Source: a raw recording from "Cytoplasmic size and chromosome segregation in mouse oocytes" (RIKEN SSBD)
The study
The authors artificially halve or double the cytoplasm of mouse oocytes, film controls alongside, and ask whether cytoplasmic size affects the acentrosomal spindle and chromosome segregation in meiosis I.

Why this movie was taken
It is one of many live confocal recordings made to compare oocytes of different cytoplasmic size. Whether this oocyte is halved, doubled or a control was not recorded, nor was its stage at the first frame. Left panel: fluorescence, a maximum projection of 11 planes 4 µm apart, so depth is lost. The archive names no markers; green (EGFP channel) is probably spindle microtubules and magenta (mCherry channel) probably chromosomes, both inferred. Right panel: transmitted light, middle plane only. The field is 53 µm wide (0.119 µm per pixel in the source data). 200 frames, about 5.04 min apart, 0 to 1003 min; 19 are missing and black. Jumps of the whole field are probably the microscope re-centring on the chromosomes. Images are smoothed, gamma 0.8, with fixed contrast per channel; a weak channel can show mostly background, and bleaching is uncorrected. The movie was not selected for its content and may be uneventful.

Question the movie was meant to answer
How do the spindle and chromosomes behave over time in this oocyte, for comparison with oocytes of other cytoplasmic sizes?

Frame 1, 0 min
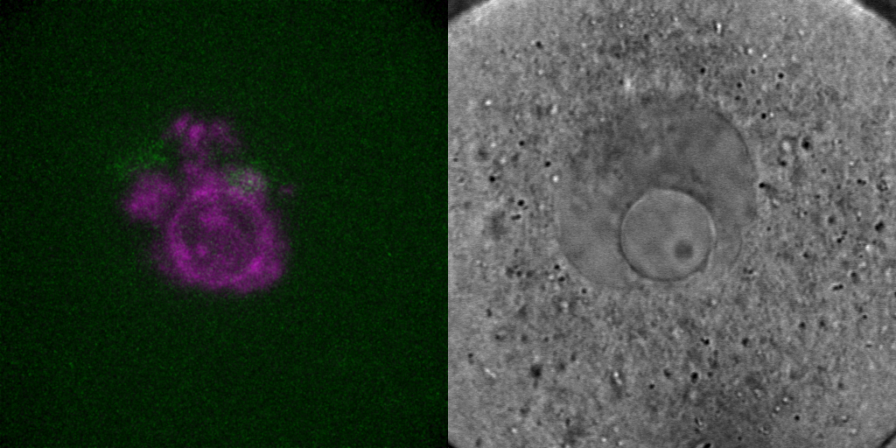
This is a mouse oocyte still in prophase I arrest or just leaving it, with its nucleus, the germinal vesicle, about 23 µm across. Low Cdk1 activity is known to maintain this arrest; when Cdk1 rises, the envelope breaks down and the chromosomes condense. Lacking centrioles, mouse oocytes build the meiosis I spindle from many microtubule-organizing centres and chromosome-driven assembly. The bivalents then align, homologs separate at anaphase, and one set goes into a small polar body. The experiment asks how cytoplasmic volume, which supplies spindle components and dilutes nuclear factors, affects spindle organization and segregation fidelity.

Transmitted light shows a smooth nuclear boundary along much of the germinal vesicle and a compact nucleolus about 11 µm wide, so breakdown has probably not occurred, although the boundary is vague on one side. The presumed chromatin marker rings the nucleolus, with clumps extending into the nucleoplasm. This resembles the "surrounded nucleolus" configuration, which in other work marks transcriptionally quiet, meiotically competent oocytes. The presumed microtubule marker shows only two faint patches near the chromatin, perhaps perinuclear organizing centres; the projection cannot show whether they lie outside the envelope. There is no spindle yet. The cell margin enters only at the corners, so the size class remains open.

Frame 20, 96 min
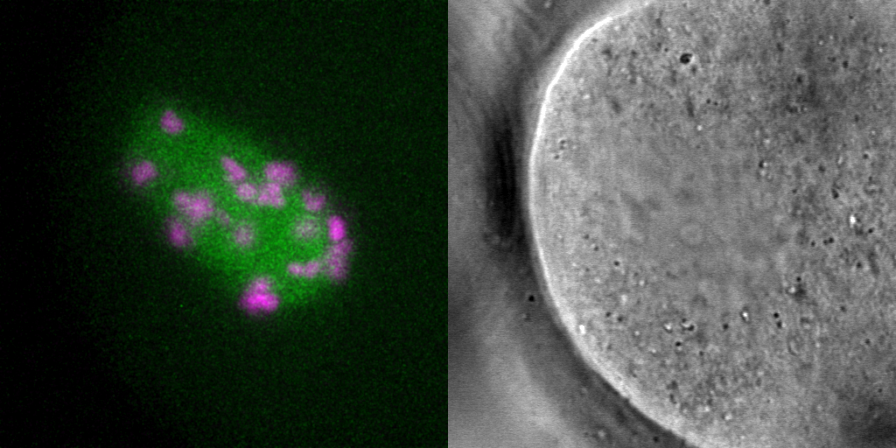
The oocyte has resumed meiosis and is assembling its first spindle. Germinal vesicle breakdown fell between 20 and 30 min. At 20 min the nucleus was still distinct, but its outline had become notched, its nucleolus had shrunk from about 11 to 9 µm, and the presumed chromatin had drawn into threads and a tight perinucleolar shell. By 30 min nucleus and nucleolus were gone and the chromatin was a bright, tangled cluster. This fits rising Cdk1 activity, though Cdk1 is not reported here.

Presumed microtubules started as one patch beside the chromosomes at 30 min and grew into a single rod passing across them from 40 to 55 min, nearly 20 µm long with one end drawn into a spike. By 66 min the rod had rounded into a mass about 16 µm across that took in most chromosomes; this then elongated into a blunt barrel of 26–30 µm by 81–96 min. In other work mouse oocytes also pass through a spherical spindle that the kinesin KIF11 stretches into a bipolar one (PMC12457643). Organizing centres and chromatin-driven nucleation probably both contribute. The bivalents separated into discrete clumps scattered along the barrel, some near its ends, so this is prometaphase without a plate.

The spindle lies off-centre, although the oocyte may have rolled. The margin's curvature argues against a doubled cell but does not separate halved from control.

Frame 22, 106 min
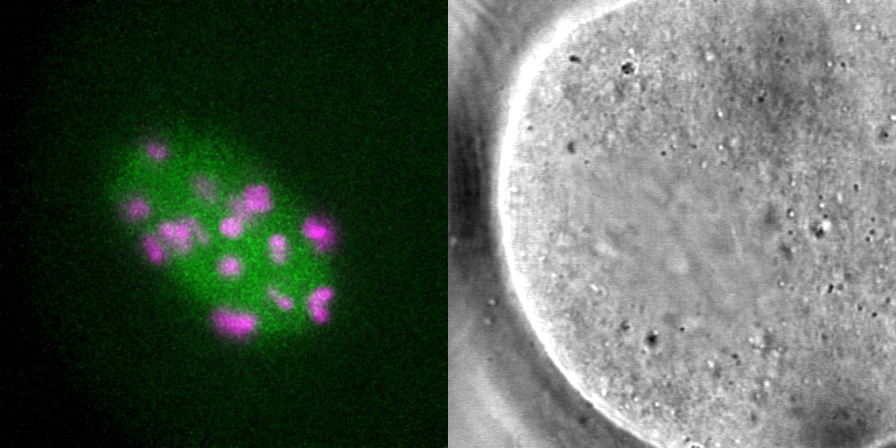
The oocyte remains in prometaphase I: the spindle is holding its shape while the bivalents are still being repositioned on it. The presumed microtubule barrel keeps its blunt ends, axis and length, roughly 30–35 µm, so the fast elongation seen by 81 min has not continued. Transmitted light shows a granule-poor, faintly streaked zone where the spindle lies, consistent with microtubules excluding larger organelles.

The bivalents move only locally. At the end facing the cell interior, neighbouring clumps of presumed chromatin part from about 4 to 8 µm, while two others come together or overlap in projection. The two clumps at the opposite end stay there, so no plate is forming. In other work, unstable kinetochore attachments and chromosome-arm forces drive such shuffling in mouse oocytes; that is probably happening here, although slight spindle rolling could mimic part of it. The spindle and nearby cell margin shift largely together, giving no clear evidence of migration toward the cortex.

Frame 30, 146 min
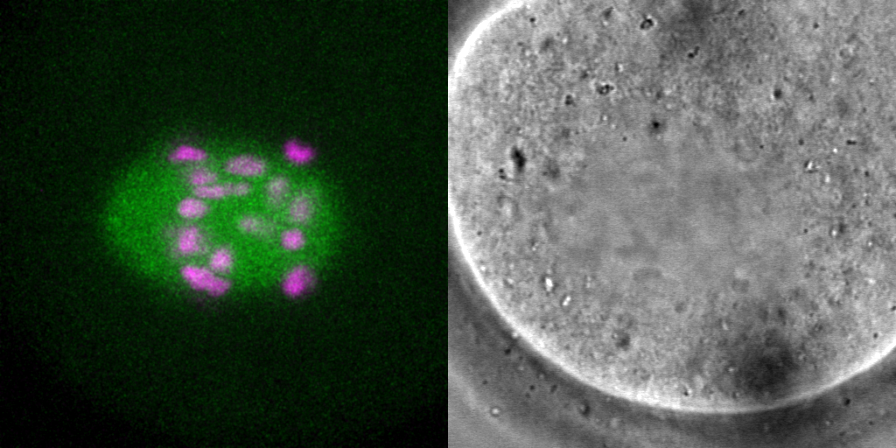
The oocyte is drawing its bivalents away from the spindle ends, a step toward alignment, though it remains in prometaphase. The presumed chromatin spans about 16 µm of spindle axis, down from nearly 28 µm. One pole keeps outlying clumps until 131 min, then is clear by 141 min, leaving an 8 µm microtubule cap. The other cap is much shorter. Bivalents now form two loose bands with a few between. They gathered from scattered positions and never formed a plate, so this is not anaphase. Several sit at the spindle margin, resembling the prometaphase belt described in mouse oocytes; chromokinesin forces along the arms probably contribute.

The spindle tapers toward the cleared pole, perhaps as poles focus. It turns roughly 40° without an obvious matching rotation of the cell. It shortens from about 33 to 29 µm by 141 min and is back near 31 µm at 146 min, a small change that tilt could produce. It moves inward rather than toward the cortex: the gap between spindle side and membrane widens from about 6–7 to 12–13 µm by 136–141 min. Motion in depth or cell rolling could exaggerate this.

The visible margin fits circles of roughly 65–70 µm, too uncertain to assign a size class.

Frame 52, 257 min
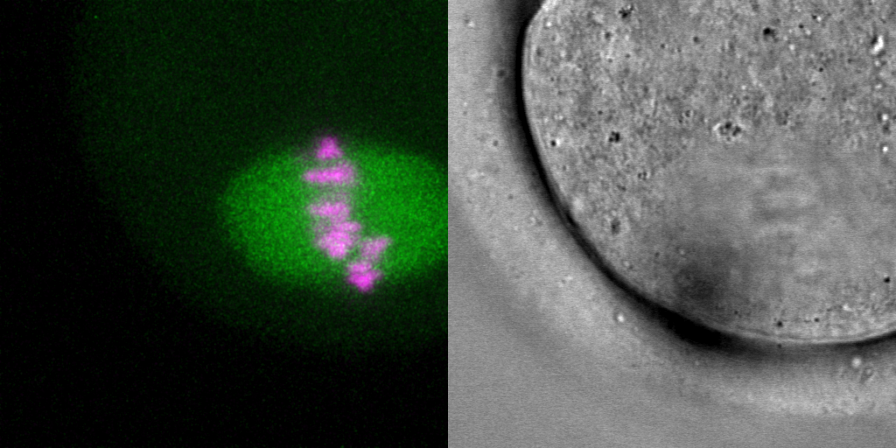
The oocyte is gathering its bivalents into a metaphase I plate, moving from late prometaphase to near-complete alignment about four hours after nuclear breakdown. Congression is not one-way: the presumed chromatin first spreads from about 16 to 21 µm of spindle axis at 161 min, narrows to 13–14 µm by 176–181 min, and forms a loose central column by 222 min. Most now occupies 6 µm, with the lower end slanting toward one pole.

Several bivalents elongate along the axis, and transmitted light shows matching streaks at midspindle from 222 min. This probably reflects homologs being pulled oppositely while cohesion holds them together; no separated sets are visible.

Presumed microtubules keep a symmetric barrel about 30 µm long, arguing against anaphase. The gap between spindle side and cortex narrows from about 12 to 7 µm, and most of that is done by 202 min; it is about 6 µm at 257 min. The approach is broadside and gradual over some 90 min. Actin-driven migration could produce it, but cell rolling or a focus change may contribute, so migration is uncertain.

Margin fits of about 58–66 µm over this interval leave the size class open.

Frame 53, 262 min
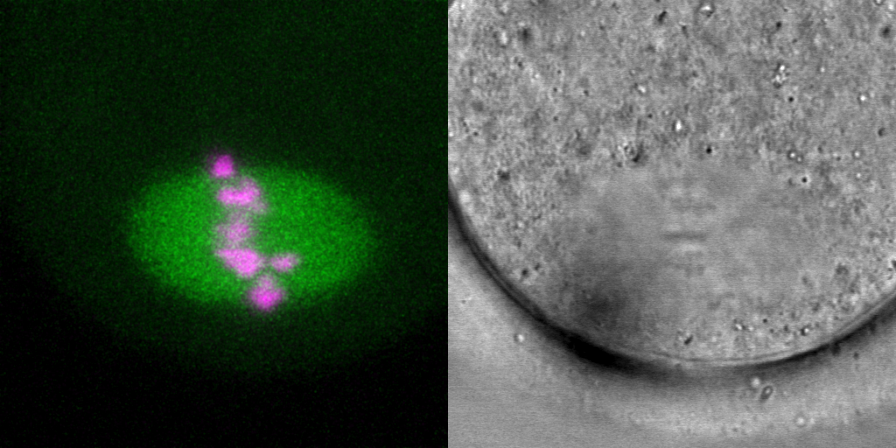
The oocyte is holding its late-prometaphase arrangement: the bipolar spindle is steady, but the plate is still incomplete. The whole spindle now lies in the field, confirming a barrel about 29 µm long and 17 µm wide, with the chromosomes near its middle, which fits balanced forces from the two halves. The apparent sideways move is shared by the cell margin, and the spindle side remains about 7 µm from the cortex, so this step shows no migration.

Only small bivalent movements remain. The outlying clump sits about 5 µm from the main group instead of 4.4 µm, and the bivalent at the upper spindle edge shifts about 1 µm the other way and looks rounder; both changes are close to what tilt could produce. One mid-plate bivalent stays about 5.5 µm long along the spindle axis, probably stretched between opposing kinetochore fibres. With no separated chromosome sets, anaphase has not begun. The outlier may still be oscillating or correcting its attachments, but attachment cannot be seen here.

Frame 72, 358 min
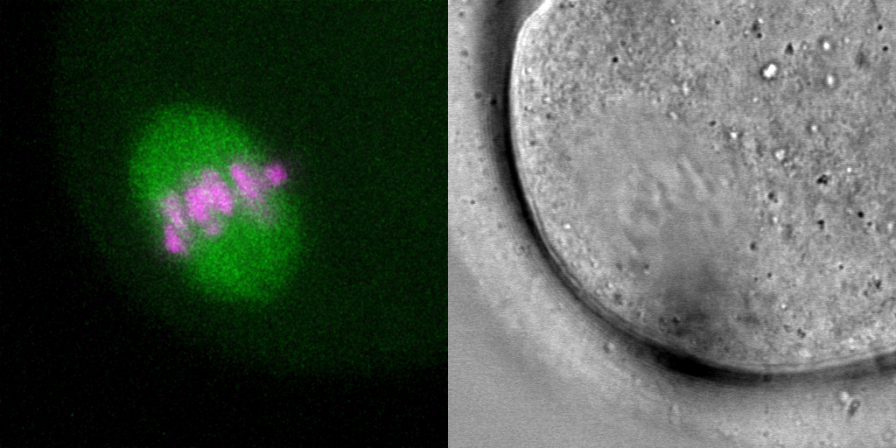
The oocyte is bringing its bivalents into a metaphase I plate, with reversals. The chromosome lagging at 262 min joins the central group by 277 min. From 287 to 302 min the presumed chromatin spreads again to over 10 µm of spindle axis while the spindle stays long, so tilt alone is an unlikely cause. It tightens to about 5–7 µm by 343 min. At 358 min the plate lies across midspindle, and several bivalents are drawn out along the axis. Kinetochore attachments are probably still being corrected, with cohesion holding the homologs together under opposing pull. No sets have separated about 5.5 h after nuclear breakdown.

The presumed microtubule barrel turns roughly 50° while remaining broadside to the cortex. The gap to the membrane shrinks by only 1–2 µm, to about 6 µm, a slow continuation of the earlier approach. Whole-cell rolling could explain the turn, but a bend in the cell margin, visible from 292 min, does not turn with it; the spindle may have moved within the cell. Its apparent shortening to about 26 µm could be tilt.

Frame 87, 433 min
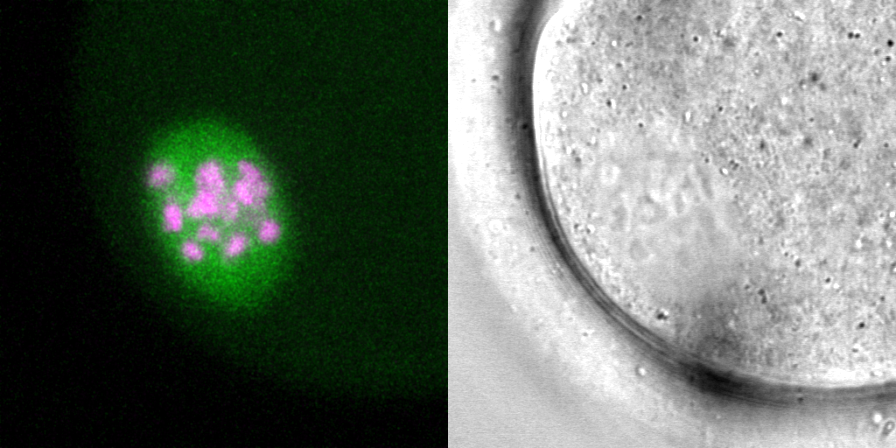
The oocyte is still in metaphase I or late prometaphase nearly seven hours after nuclear breakdown, and its spindle has probably tipped toward the viewing axis. At 373 min the presumed chromatin still forms a plate across midspindle. It covers about 10 µm of the projected axis by 388–408 min, widens to 13–14 µm at 428 min, and has begun to narrow again at 433 min.

A flat plate viewed obliquely would open out this way. The presumed microtubule barrel's apparent length falls in step, from 26 to about 24 µm at 408 min and 21–22 µm at 428 min, before recovering to 24 µm. A tilt of roughly 35°, then 50°, would account for this. Bivalents look rounder and more separate, some ring-like in transmitted light, which fits a more end-on view. Some may really have left the plate, which a projection cannot exclude.

Anaphase is unlikely: chromosomes lie between the outer clumps, no two sets move apart, and the spindle does not lengthen. The spindle assembly checkpoint may still be restraining APC/C, but nothing here reports it. The gap to the cortex narrows a little further, to 4–5 µm, which could be slow migration, rolling or the tilt itself.

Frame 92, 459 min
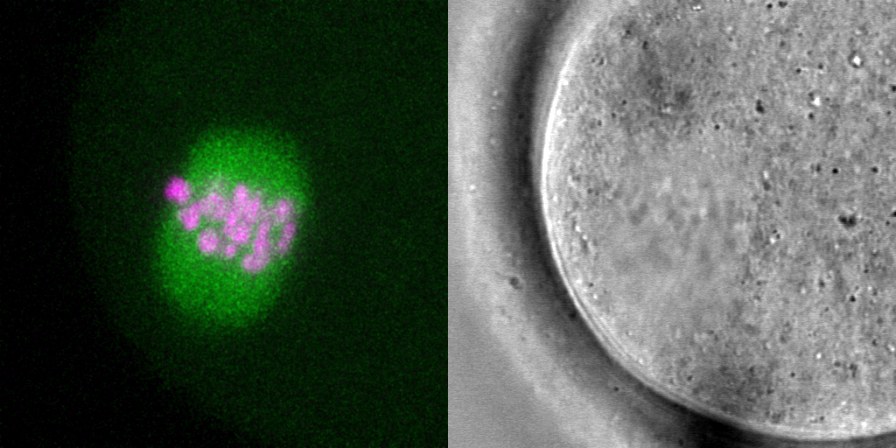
The oocyte is still in metaphase I or late prometaphase about 7.3 h after nuclear breakdown, and its spindle has probably swung back toward a side view. The presumed microtubule body looks shortest and roundest at 449 min, about 21 µm long, with bivalents scattered over some 14 µm of it. By 454 min it measures about 25 µm, leans the other way, and carries its chromosomes in a slanting midspindle band about 8 µm thick. Such a coordinated change within 5 min is more easily explained by rotation than by congression, supporting the earlier view that the plate had opened out by tilting. The bend in the cell margin softens over the same period, so whole-cell rolling or a focus shift may contribute.

One compact bivalent sits at the cortex-facing edge of the plate, at or just beyond the spindle margin. It may be incompletely incorporated, but its attachment cannot be judged. Microtubules flank the band on both sides and no two sets separate, so anaphase has not begun.

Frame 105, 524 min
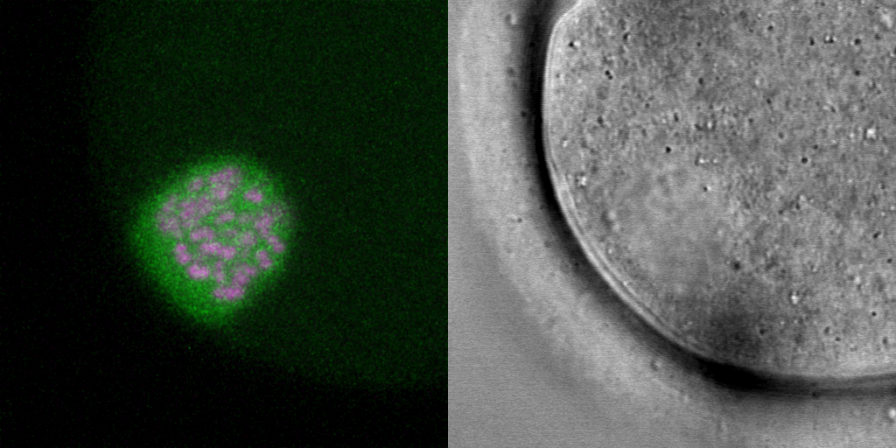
The oocyte is probably beginning anaphase I about 8.3 h after nuclear breakdown, with the spindle viewed obliquely. At 514 min the presumed chromatin still forms about 16–18 compact clumps. By 524 min it forms roughly 25–30 smaller, dimmer pieces across a 14–16 µm patch. Homologs parting along a tilted axis would produce this, with both sets superimposed in projection. It would follow APC/C activation and separase cleavage of arm cohesin, neither of which is reported here. Further tilt or a focus change remains possible, since no two distinct sets are visible.

Before this, the barrel had again turned toward the viewing axis: the bivalents opened from a band into a ring-like array by 494 min. The outlying bivalent joined their periphery by 504 min.

The spindle also approaches the cortex. Its gap of about 6 µm at 459 min drops to 3–4 µm by 464 min, too fast for migration alone, so a turn of the spindle or cell probably contributes. It holds there to 504 min, then closes to almost none in projection by 514–524 min, with a chromosome-free microtubule cap facing the membrane. Pole-first movement driven by actin would explain this last step, but depth overlap may exaggerate the contact.

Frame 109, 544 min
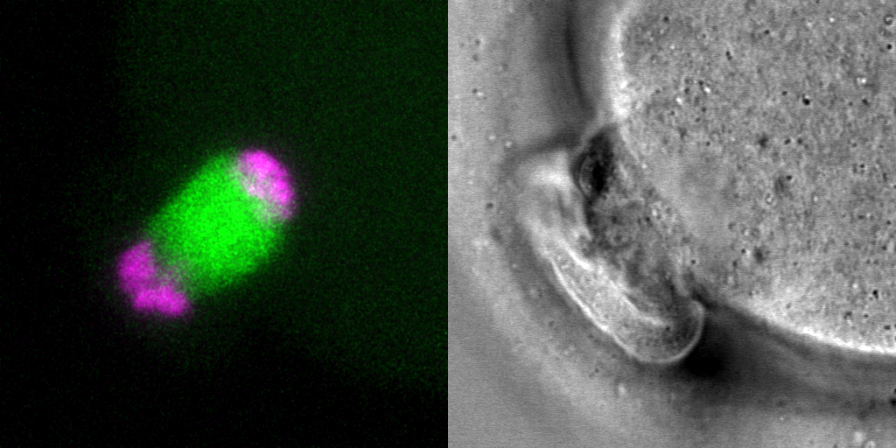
The oocyte is in anaphase I to early telophase, sending one chromosome set into a forming first polar body. The 529 min frame confirms the suspected anaphase onset near 524 min. Two presumed chromatin sets are then about 12 µm apart, widening to 15 µm at 534 min and more slowly to 18 µm now. Part of that first step is probably the spindle swinging from an oblique to a side view, with its axis now pointing straight out through the cortex. A faint patch trails between the sets at 529 min and is joined to the cortex-side set by 534–539 min, probably a lagging chromosome or part of a tilted set. No bridge is visible, and each set compacts.

The presumed microtubules lose their caps beyond the chromosomes and brighten between them, suggesting an antiparallel central spindle, although reduced depth or tilt may contribute. Transmitted light shows the overlying cortex bulging as two lobes by 529 min, then forming one protrusion that becomes a wrinkled crescent. The outer set enters this protrusion while the inner set stays in the oocyte. In other mouse oocytes, loss of Cdk1 activity at anaphase triggers formin-driven actin that pushes the spindle into the cortex and makes it protrude (PMC6168559); that probably happens here. A microtubule bundle roughly 11–12 µm wide still spans the neck, so cytokinesis appears incomplete.

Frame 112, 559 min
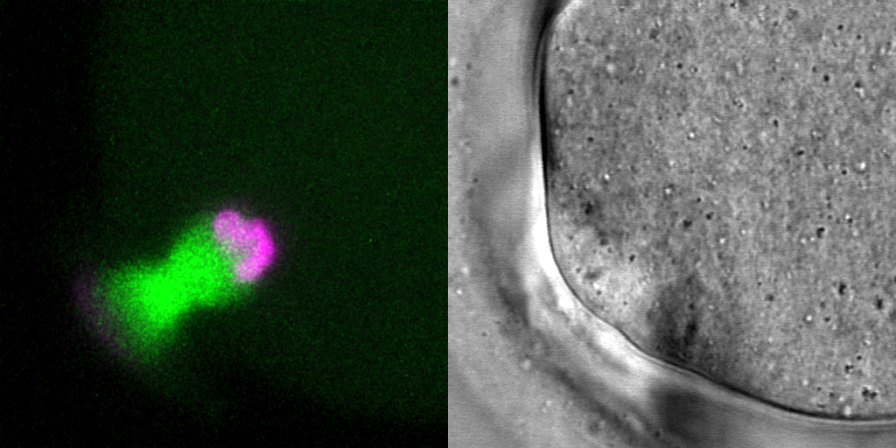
The oocyte is now visibly pinching the anaphase spindle as it pushes out the first polar body. From 544 to 559 min, the presumed central-spindle microtubules change from a barrel about 12–13 µm wide into an hourglass with a waist near 7 µm, most of the narrowing occurring by 554 min, and they stay brightest at or beside the waist. A contractile actomyosin ring probably compresses antiparallel bundles there; transmitted light shows sharp clefts at the protrusion's base at 549–554 min. A broad bundle still crosses the waist, so abscission has not occurred.

The chromosome sets part slowly, from about 18 to 20–21 µm by 554 min, without a visible chromatin bridge. The inner set stays compact and looks horseshoe-shaped by 559 min.

The polar body has probably not retracted: its disappearance from transmitted light at 559 min, with the outer set fading to a faint arc while the waist persists, fits a shift in focus that leaves that set at the edge of the imaged depth.

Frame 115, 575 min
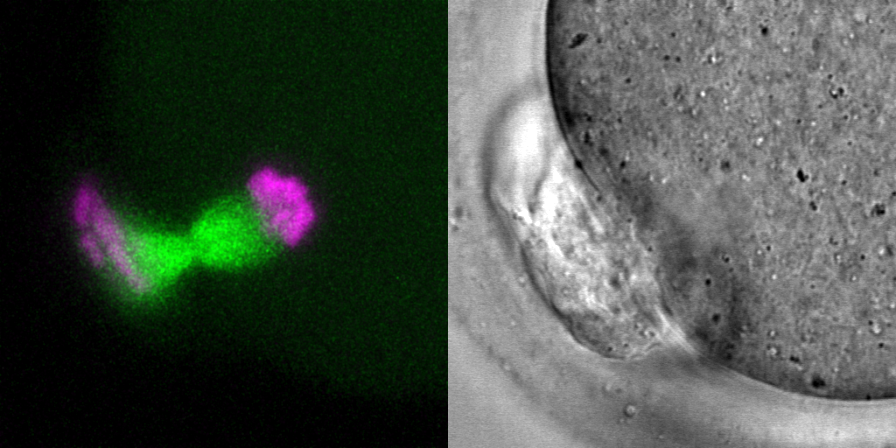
The oocyte is tightening the neck between itself and the first polar body, and the late-anaphase spindle is turning into a midbody-like structure about 50 min after the suspected anaphase onset. The presumed central-spindle microtubules narrow slowly from about 7 µm at 559 min to 5–6 µm at 570 min, then to about 4 µm at 575 min. The ring probably bundles them into a stalk as it closes. Continuous signal still crosses the neck, so abscission is not evident. The two halves also bend about the waist: the inner becomes rounded, while the outer fans toward its chromosomes.

The chromosome sets lie about 19–21 µm apart, little changed since 554 min, so separation pauses or slows while constriction continues, although the outer set's shift in depth could hide some of it. The inner set is a compact mass 9–11 µm across; the outer looks like two thin, parallel bands about 15 µm long, probably a broad plate seen obliquely. No chromatin bridge is visible.

The wrinkled polar body and its chromosomes reappear together by 570 min, supporting the earlier focus-shift explanation. Its boundary with the oocyte now passes through the spindle waist.

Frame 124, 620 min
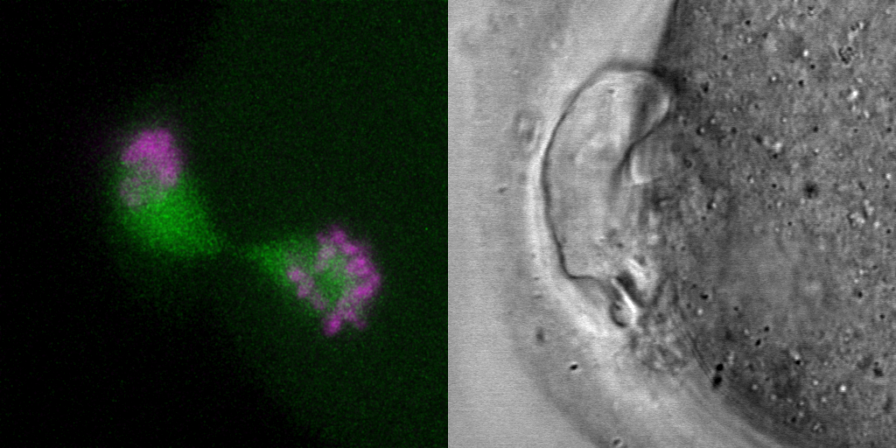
The oocyte is finishing first polar body cytokinesis, and its retained chromosomes are probably entering prometaphase II. The presumed central-spindle microtubules thin slowly to a fine neck by 615 min. By 620 min only a faint trace joins the two halves, probably a midbody remnant losing microtubules. Abscission is not established, because a thin bridge could be too dim or out of focus.

The chromosome sets resume parting, from about 21 to 25 µm by 585–595 min, then hold near 25–26 µm, although tilt may contribute. The inner set stays compact through 600 min, but from 610 min it opens into distinct pieces, which form a ring 11–13 µm across by 620 min. Microtubules fade from the midzone and extend among these pieces, perhaps starting the second spindle. Mouse oocytes normally skip interphase as Cdk1 activity rises again. A turn toward a face-on view probably helps form the ring.

The outer set remains a blurred cup. Its polar body gains a smoother outline, with small blebs at the base.

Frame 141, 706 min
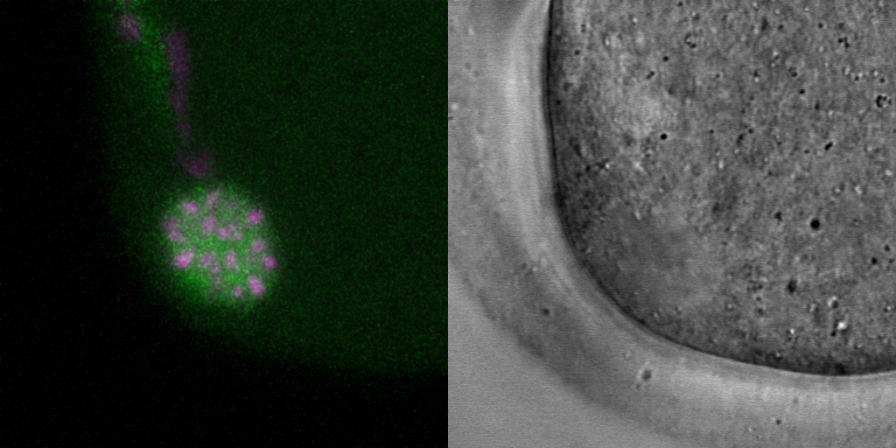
The oocyte has built its second meiotic spindle, supporting the earlier reading of entry into meiosis II. The last visible microtubule link to the polar body is lost by 625 min, so the midbody microtubules have probably gone, though abscission itself is unproven. At 630–635 min the presumed microtubules form a separate mass with the chromosomes spread round its rim, a ring about 18 µm across that recalls the belt of early prometaphase. The chromosomes then draw in and fill the face of the mass. By 675 min the spindle looks like a round disc that stays about 13–14 µm across, with some 18–20 compact chromosomes scattered over it. That is near the 20 of a normal mouse egg, but overlap prevents an exact count. It is probably a plate seen end-on, so a prometaphase or metaphase II spindle lying roughly parallel to the cortex 3–4 µm away. Alignment cannot be judged from this view.

The polar-body chromatin stretches from about 11 µm into a string of pieces nearly 30 µm long by 691 min, as nearby microtubules dim. Its lower end projects well inside the oocyte margin and by 701 min abuts the second spindle in projection. The polar body has probably flattened over or under the oocyte, but chromatin re-entry cannot be excluded.

